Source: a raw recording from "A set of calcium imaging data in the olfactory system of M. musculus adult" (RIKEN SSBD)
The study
The authors use in vivo two-photon GCaMP imaging of sensory neuron cell bodies, their axon terminals in glomeruli, and mitral/tufted cells, comparing activity during nasal airflow and during odors at several dilutions.

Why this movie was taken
It is one trial of a series that includes odor and increased-airflow trials; narrow strips were scanned at about 28 Hz to follow single sniff cycles. Here the odor is amyl acetate 1:2000 (inferred from the file label), with artificial sniffing, one cycle per 0.6 s (inferred). The strip is olfactory bulb glomeruli, with GCaMP (variant not recorded) inferred to be in mitral/tufted cell dendrites. Both panels show the same 445 x 24 µm strip, 0.66 µm per pixel, enlarged 3x. Top: fluorescence in gray. Bottom: dF/F against the mean of 36-41 s, blurred 4 µm; black no change, red +30%, yellow +80%, white +150% or more, blue -25%, cyan -50%. Frames are 0.107 s apart, each the mean of 3 scans, from 36.0 to 63.9 s of a 70 s recording. Odor times are not recorded; onset near 43 s is only inferred from sampled trials of the series. There is no breathing trace and no motion or bleaching correction. The trial was not chosen for its content and may be uneventful.

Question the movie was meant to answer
Does fluorescence in the strip change during the recording, where and when, and does any change follow the sniff cycle?

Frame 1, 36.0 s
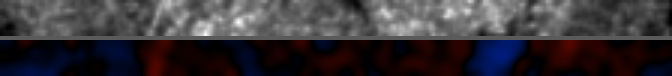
The strip crosses the glomerular layer of the olfactory bulb, where the apical tufts of mitral and tufted cells receive glutamate from sensory axons. Each glomerulus collects axons from neurons expressing one odorant receptor, and with mouse glomeruli roughly 50-100 µm wide, these 445 µm probably span several. Periglomerular and short-axon cells add inhibition, so a tuft can be excited or suppressed. GCaMP, inferred to be in the mitral/tufted dendrites, reports calcium entering with synaptic drive and spikes. In other work, airflow alone can drive this pathway, partly because some sensory neurons respond to mechanical force. The trial asks how amyl acetate alters activity on top of artificial sniffs, with 0.6 s cycles sampled about five or six times each.

The dendrites now appear to be near resting calcium, before the inferred odor onset. Mottled baseline fluorescence, brighter through the middle of the strip, fits densely packed tuft neuropil, and the darker gaps may be glomerular borders or vessels. Most of the tissue lies close to its reference mean, with a modest dip in one patch right of centre and a slight rise in a narrow band left of centre. These could be sniff-locked or spontaneous activity, but noise or small tissue movement could produce them too, and one frame cannot reveal a rhythm.

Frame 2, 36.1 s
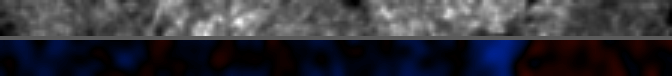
The mitral/tufted dendrites stay near resting calcium, with no clear event over this 0.1 s, about a sixth of a sniff cycle. The slight rise left of centre has nearly gone. Calcium extrusion and GCaMP unbinding usually take a few hundred milliseconds, so so quick a fade fits noise or small tissue movement better than a dendritic transient ending.

The dip right of centre persists in the same place, which makes scan noise alone a less likely cause. It now meets slightly raised tissue at a fairly sharp edge. That edge could be a border between two glomeruli, whose tufts receive different receptor inputs and can sit at different phases of the sniff cycle. The dip might then be a trough between sniff-driven calcium rises, or local inhibition, but tissue shifting beside a dark gap could look the same. Whether it returns every 0.6 s would help, though breathing-linked movement could also repeat.

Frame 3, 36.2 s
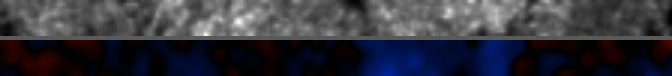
The mitral/tufted tufts beside the mid-strip gap are falling toward lower calcium, from about 3% above their mean at 36.0 s to 7% below it now. The narrow patch beyond them hardly changes, at 8-10% below its mean throughout, so the roughly 95 µm that now looks uniformly low is one falling group of about 65 µm beside a patch that was already low. The gap looks like a natural border, and 65 µm suits one glomerulus. Mitral and tufted cells of one glomerulus share sensory input, and mitral cells are electrically coupled, so their tufts would be expected to fall together.

The reference mean averages over many sniff cycles, so a value below it could simply be the trough after an airflow-driven rise, with calcium extruded faster than synaptic drive replaces it. Periglomerular inhibition is another possibility. The tissue texture hardly shifts sideways, which weakens the movement explanation, though a small change in focal depth remains possible. Tissue beyond the sharp edge has drifted back toward its mean. A recovery within about 0.3 s, then recurrence, would favour sniff coupling.

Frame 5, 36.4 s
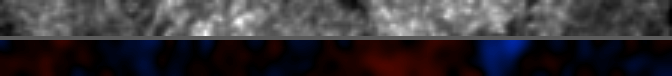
Mitral/tufted tufts beside the mid-strip gap have probably just received a burst of sensory input. About 65 µm of neuropil stayed low through 36.3 s, then rose from 6% below its mean to 5% above it within one 0.1 s step. A fast rise fits calcium entering through glutamate receptors and voltage-gated channels, and tufts sharing one receptor's axons should rise together. The cause could be airflow at the start of a new sniff, since this precedes the inferred odor onset. The neuropil texture brightens in place, which argues against sideways movement but not a change in focal depth.

The roughly 25 µm patch next to it remains low, so the two are probably separate units, perhaps neighbouring glomeruli. Having stayed low since 36.0 s, that patch could have a later sniff phase or sustained inhibition. One rise does not establish a rhythm; a repeat near 37.0 s would support sniff coupling.

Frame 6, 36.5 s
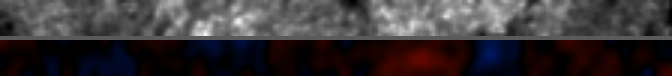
The mitral/tufted tufts beside the mid-strip gap are still taking in calcium, or at least holding what they gained: the rise first seen at 36.4 s persists for a second frame and strengthens in a core within the same roughly 65 µm. That persistence makes scan noise less likely. A rise continuing over about 0.2 s fits a sniff-driven burst of receptor input, smoothed by GCaMP's kinetics, with tufts of one glomerulus responding together.

The neighbouring low patch is beginning to recover, mostly on the side away from the active tufts. It could be a second unit in a later sniff phase, or inhibition wearing off. However, the recovering part lies over a dark gap, where low baseline fluorescence and a slight tissue shift can exaggerate dF/F, so I trust this change less than the rise. Elsewhere the tissue shows only weak, scattered changes. Whether the active tufts now fall and rise again near 37.0 s remains the test of sniff coupling.

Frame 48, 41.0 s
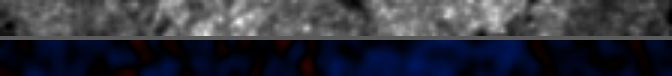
The mitral/tufted tufts beside the mid-strip gap keep cycling between higher and lower calcium, once per sniff and with no lasting shift since 36.5 s, still before the inferred odor onset. They peak every 0.6 s, from 37.1 to 40.7 s, at roughly 4-7% above their mean. In the last cycle they are low at 40.5 s, near their mean at 40.6, raised at 40.7-40.8 and low again by 41.0, an excursion of about 13% from trough to peak. This fits airflow-driven receptor input followed by calcium extrusion. The tissue shifts sideways by no more than about 0.1 µm on this rhythm, so lateral movement cannot explain it; without a breathing trace, a small repeated focus change is harder to exclude.

Tissue beyond the narrow low patch rises about 0.1 s later, at 40.8 s, perhaps a second glomerulus with a later phase. The patch itself stays low through this cycle, so my later-phase idea for it looks wrong. It has wandered over seconds instead, rising to 11-13% above its mean near 38.5 and 39.8 s before falling again. That fits slow network input or inhibition better than sniff drive, though local tissue movement remains possible.

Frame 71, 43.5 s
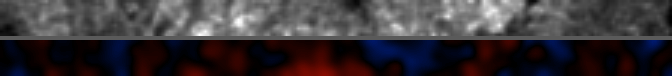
The mitral/tufted tufts beside the mid-strip gap go through further calcium cycles, still on the airflow rhythm. In the latest they are slightly low at 42.9 s, rise by 43.1, peak near 43.2 at about 9% above the mean (more in the core), and are low again by 43.5. This peak comes about four 0.6 s sniffs after the one at 40.7 s, with a peak at each sniff between them, which strengthens the case for sniff coupling. The recent peaks, 8-11%, are a little higher than before 41 s.

The narrow patch beyond them stays low from 40.5 to 43.1 s through several sniffs, then jumps to about 7% above its mean at 43.2 and remains raised as its neighbours fall. A patch that skips sniffs and then holds its gain is following a slower drive, such as network input or relief from inhibition, more than a late sniff phase.

At 43.5 s, tufts on the other side of the gap brighten by about 7% over 60 µm, out of phase with the falling group. A different glomerulus may be receiving its first amyl acetate input, since odor onset is inferred near 43 s, but one frame cannot separate that from noise or airflow drive. Growth over the next sniffs would favour odor.

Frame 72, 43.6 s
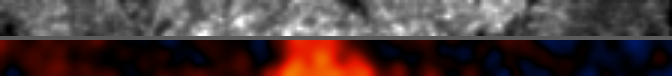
The mitral/tufted tufts of what is probably one glomerulus are now taking in calcium strongly, most likely because amyl acetate has reached sensory neurons carrying its receptor. The group that was up about 7-10% at 43.5 s climbs to roughly 25-50% within 0.1 s, well beyond the airflow peaks of about 10% seen earlier across the gap. In a sister trial of the same strip, more nasal airflow without this odor raised these tufts by only about 10%, so airflow alone is an unlikely cause. The jump fits a synchronous glutamate volley recruiting dendritic spikes and voltage-gated calcium channels, with electrical coupling helping sister mitral cells fire together.

The response has steep borders and widens from about 40 to 70 µm toward one edge of the strip, as if the scan cuts across part of a round glomerulus. Its neuropil brightens in place while neighbours stay near their mean, so noise or a general focus shift is unlikely.

The airflow-driven group across the gap has only recovered from its trough, so it shows neither odor drive nor clear lateral inhibition yet. A fall and renewed rise about 0.6 s later would show sniff-by-sniff odor delivery.

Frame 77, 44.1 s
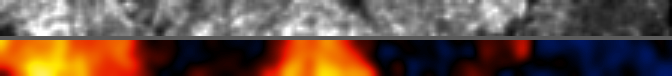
A second group of mitral/tufted tufts, at the end of the strip, is now strongly driven. It starts about 0.2 s after the first group and climbs more slowly, from about 10-20% at 43.7 s to roughly 65% in its outer half and 45% nearer its border by 44.1, brightening in place behind a steep edge. All of its roughly 90 µm reaches half its rise at the same moment, near 43.8 s, so it behaves as one unit, perhaps a single glomerulus. Amyl acetate acting on another receptor could drive it, with weaker affinity or slower odor arrival causing the delay. But in a sister trial these tufts also rose, by about half as much and at the same time, when only nasal airflow increased. They may therefore respond to the start of the stimulus, including a change in flow, as well as to odor.

The first group peaks near 43.7-43.8 s, eases from about 49 to 41%, then rises again at 44.1, as a new sniff would produce; the shallow dip suggests that calcium or GCaMP signal does not clear between sniffs.

Across the gap, tufts rise weakly at 43.7-43.8 s and fall by 44.0, keeping their airflow rhythm without odor drive. The narrow patch stays raised. Tissue beyond it has dropped to about 5% below its mean since the odor response began, possibly through inhibition, though a small focus shift near onset could contribute.

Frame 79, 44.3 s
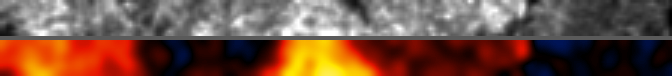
The mitral/tufted tufts of the first odor-driven glomerulus are receiving a second volley of receptor input, as expected if each sniff delivers a fresh pulse of amyl acetate. They climb from about 50-70% at 44.1 s to roughly 65-90% by 44.2 and hold there, one 0.6 s cycle after their first peak and somewhat higher. Calcium left from the first sniff probably adds to the new influx.

Across the gap, the airflow-driven tufts rise together at 44.2 s, from slightly below their mean to about 10-15% above it. This matches their pre-odor cycles, so they show neither clear odor drive nor strong lateral inhibition.

The end-of-strip group instead slips from mostly 50-90% to about 40-65%. That opposite direction argues against a uniform brightness or focus change, and fits its later phase: calcium is being cleared after its delayed first rise, though early adaptation is possible. A renewed rise near 44.6-44.7 s would favour sniff coupling.

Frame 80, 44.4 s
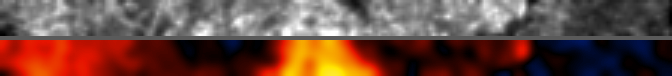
The mitral/tufted tufts at the end of the strip are clearing calcium after a single strong rise, with no new volley yet. The outer half falls from about 47 to 33% above the mean in 0.1 s and the half nearest the inner border from about 32 to 22%. Each loses close to a third of its signal, so the border half is weaker but not faster, as expected if one glomerulus is driven unevenly across the section. A decay this quick fits extrusion and GCaMP unbinding once input pauses. Tissue just beyond the border rises from about 4 to 10% as the group falls, roughly two to three times its frame-to-frame scatter. That could be a small separate response or a slight tissue shift, and one step cannot decide.

The first odor-driven glomerulus eases only slightly, from about 71 to 63%, which suggests stronger or more sustained input there. Across the gap, the airflow-driven tufts have started down from their 44.2-44.3 s rise, on their earlier rhythm. The narrow patch remains raised, as it has through rises and falls of its neighbours, so it is not simply following the sniff. Whether the end group rises again near 44.6-44.7 s will test sniff coupling against a one-time response.

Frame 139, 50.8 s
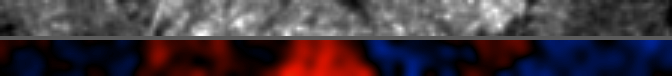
The two strongly driven mitral/tufted groups have parted ways. The end-of-strip group finished its response almost at once: it fell to its mean by about 45.1 s, with no second rise at 44.6-44.7, and has stayed there or slightly below. One volley lasting about 1.3 s, while sniffing continued, points to fast adaptation, feedback inhibition or a response to stimulus onset.

The first odor-driven glomerulus has instead been excited on every sniff. Its peaks, 0.6 s apart, decline from about 69% at 44.9 s to 41% at 47.2 and 30% at 50.3, each followed by a trough; the latest trough, at 50.7 s, is about 12%, and the tufts are rising again by 50.8. Amyl acetate is therefore probably still arriving, with the response adapting. In other work, habituation of glomerular odor responses over about 30 s was traced mainly to the sensory neurons [PMC4585128].

Across the gap, the airflow-driven tufts still cycle by about 6% either side of their mean, so weaker sniffs do not explain the decline. Tissue beyond the narrow patch has stayed 4-5% below its mean since odor onset, and its airflow ripple has shrunk to about half. More airflow raised the same tissue in a sister trial, so bleaching is unlikely and odor-evoked inhibition is plausible. The narrow patch fell below its mean after 46 s and rose again for about 1 s around 50.6, a slow course rather than a sniff phase.

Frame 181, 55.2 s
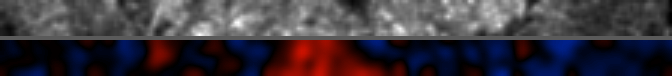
The first odor-driven glomerulus is still excited on every sniff, and its mitral/tufted tufts have settled closer to their pre-odor calcium level. Its peaks fall from about 27% at 50.9 s to 19% at 55.15, and its troughs from about 11% to 6%. After the trough at 54.8-54.9 s it rises within 0.2-0.3 s, about eight 0.6 s sniffs after the 50.3 s peak. Leftover calcium alone cannot produce repeated rises, so amyl acetate is probably still being delivered to slowly adapting sensory input.

Across the gap, tufts are low at 54.8-54.9 s and recover to near their mean by 55.15. They follow the odor-driven glomerulus by about 0.06 s on average, so both receive input on the same sniff. Their ripple keeps its size, but since about 53 s it rides on a level some 4% below the mean, with peaks barely above it. Tissue beyond the narrow patch remains about 5% low, with its airflow ripple still reduced. Odor-evoked inhibition would explain both, though slow focus drift is possible. The end-of-strip group stays slightly below its mean, showing no renewed odor response.

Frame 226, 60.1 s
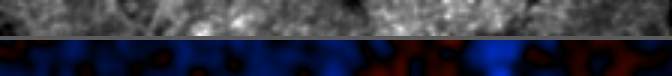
The first odor-driven glomerulus has lost its drive: the last sniff pulse peaks near 55.2 s, the one due about 0.6 s later does not come, and its mitral/tufted tufts drop to about 6% above the mean by 55.5 s, to the mean by 55.9 and to 6% below it by 56.5. Sniffing goes on, because the airflow-driven tufts across the gap keep cycling, reaching about 7% above their mean near 60.0 s. The odor has therefore probably been switched off, about 12 s after onset; in a sister trial the response to extra airflow also ends near 55.5 s.

Other tissue is released at the same time. Peaks across the gap jump from near 1-3% to about 10% at 56.3 and 57.0 s, then settle back. Tissue beyond the narrow patch, some 5% low throughout the odor response, returns to its mean between 55.8 and 56.4 s and regains its full airflow ripple. A lift timed to the end of odor drive fits relief from inhibition better than focus drift. In other work, stronger odor excitation came with more suppression in subsets of mitral/tufted glomeruli [PMC11908152].

The odor-driven glomerulus stays 5-8% below its mean. Nearly the same dip occurs in the airflow trial, where this glomerulus was barely excited, so bleaching, focus drift or a network state is likelier than an after-effect of its own response. The end-of-strip group hovers near its mean. The narrow patch is mostly low, with slow fluctuations.

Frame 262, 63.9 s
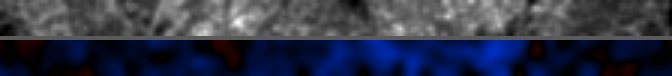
The sniff-locked airflow response has outlasted the amyl acetate response. The tufts across the gap go through another calcium cycle: about 6% below their mean at 63.4 s, 5% above it at 63.5-63.6, then falling to 10% below by 63.9. This peak comes about six 0.6 s sniffs after the one near 60.0 s, and the ripple since the odor ended is as large as before it.

Tissue beyond the narrow patch peaks about 0.1-0.2 s later, at 63.7 s, as it did at 40.8 s. A delay of about 0.1 s holds across the cycles before, during and after odor, which suggests a second airflow-driven glomerulus with a later phase and argues against uniform focus movement.

The first odor-driven glomerulus stays about 4-6% below its mean. Its sniff ripple is down to about 1%, the same as before odor, so its odor drive has ended. The end-of-strip tufts are weakly raised at 63.4-63.6 s and then fade. A ripple of about 1.5%, some 0.2 s ahead of the gap-side tufts, runs through this period and also the pre-odor one, so slight airflow drive at its own phase is likelier than noise. The narrow patch stays mostly low, apart from a partial recovery near 60.8 s, consistent with slow inhibition or focus drift.

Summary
Mitral/tufted apical tufts share sensory input within each glomerulus, so each receptor-defined unit can respond as a group. Throughout the movie, tufts beside the mid-strip gap cycle by about 12-14% from trough to peak, once per 0.6 s, probably driven by airflow. At 43.5-43.6 s the tufts of a probable glomerulus across the gap jumped to about 37% above their mean, most likely on amyl acetate arrival, and reached about 70% at 44.3 and 44.9 s. They then fired a pulse on every sniff while the peaks declined to about 19% at 55.15 s, as expected if receptor input adapts. The next pulse was missing and the excess was gone by 55.9 s, so the odor probably ended after about 12 s. An end-of-strip group rose about 0.2 s after the first, peaked at 44-66% near 44.1 s and was back at its mean by 45.1 s without a second pulse. Tissue beyond the narrow patch fell by 4-5% during the odor response and lost about half of its airflow ripple; both returned within about 1 s of its end.

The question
Yes, fluorescence changes: strongly in the first unit from 43.5 to about 55.9 s and in the end-of-strip group from about 43.6 to 45.1 s, and weakly as a decrease beyond the narrow patch from about 43.6 to 56 s. The first unit follows the sniff, with a period of 0.60 s and peaks in every cycle. The gap-side tufts keep the same period before, during and after odor, and tissue beyond the patch follows about 0.1 s later. Sideways movement on this rhythm is 0.1 µm or less, too little to explain it. The end-of-strip response is a single event and the narrow patch mostly wanders over seconds, so neither mainly follows the sniff. Airflow and odor times are unrecorded, and a sniff-locked focus change cannot be fully excluded.

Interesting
1. The first unit keeps a clear pulse per sniff while its level falls. From about 45 to 48 s each fall from peak to trough is 17-31 points, later about 13-18, so troughs deepen relative to peaks as the level under them declines. Clear dips near the top argue against strong GCaMP saturation. Adaptation of the sensory neurons is a likely cause, as found elsewhere for habituation [PMC4585128]. Imaging their axon terminals and varying sniff rate and dilution would test it.

2. Odor seems to suppress airflow-driven tissue unevenly. Beyond the narrow patch, the level and ripple fall at onset; gap-side tufts keep their ripple but sink about 4% late in the odor, and their peaks rebound to 10% just after it ends. More airflow raises both regions in a sister trial. Inhibition from odor-driven glomeruli is plausible, and elsewhere strong lateral inhibition comes from only about 5% of surrounding glomeruli [PMC6367436]. Confidence is moderate, because the tissue texture shifts slightly near onset. Blocking GABA receptors and adding a calcium-insensitive marker would test it.

3. The end-of-strip group gives one transient to odor and a similar one, about half as large, to increased airflow alone. It may detect stimulus onset or flow as well as amyl acetate. Clean-air valve switches and steps in flow would separate these. The first unit's dip of 5-8% after 56 s is also nearly matched in the airflow trial, so it need not be an after-effect of odor excitation.

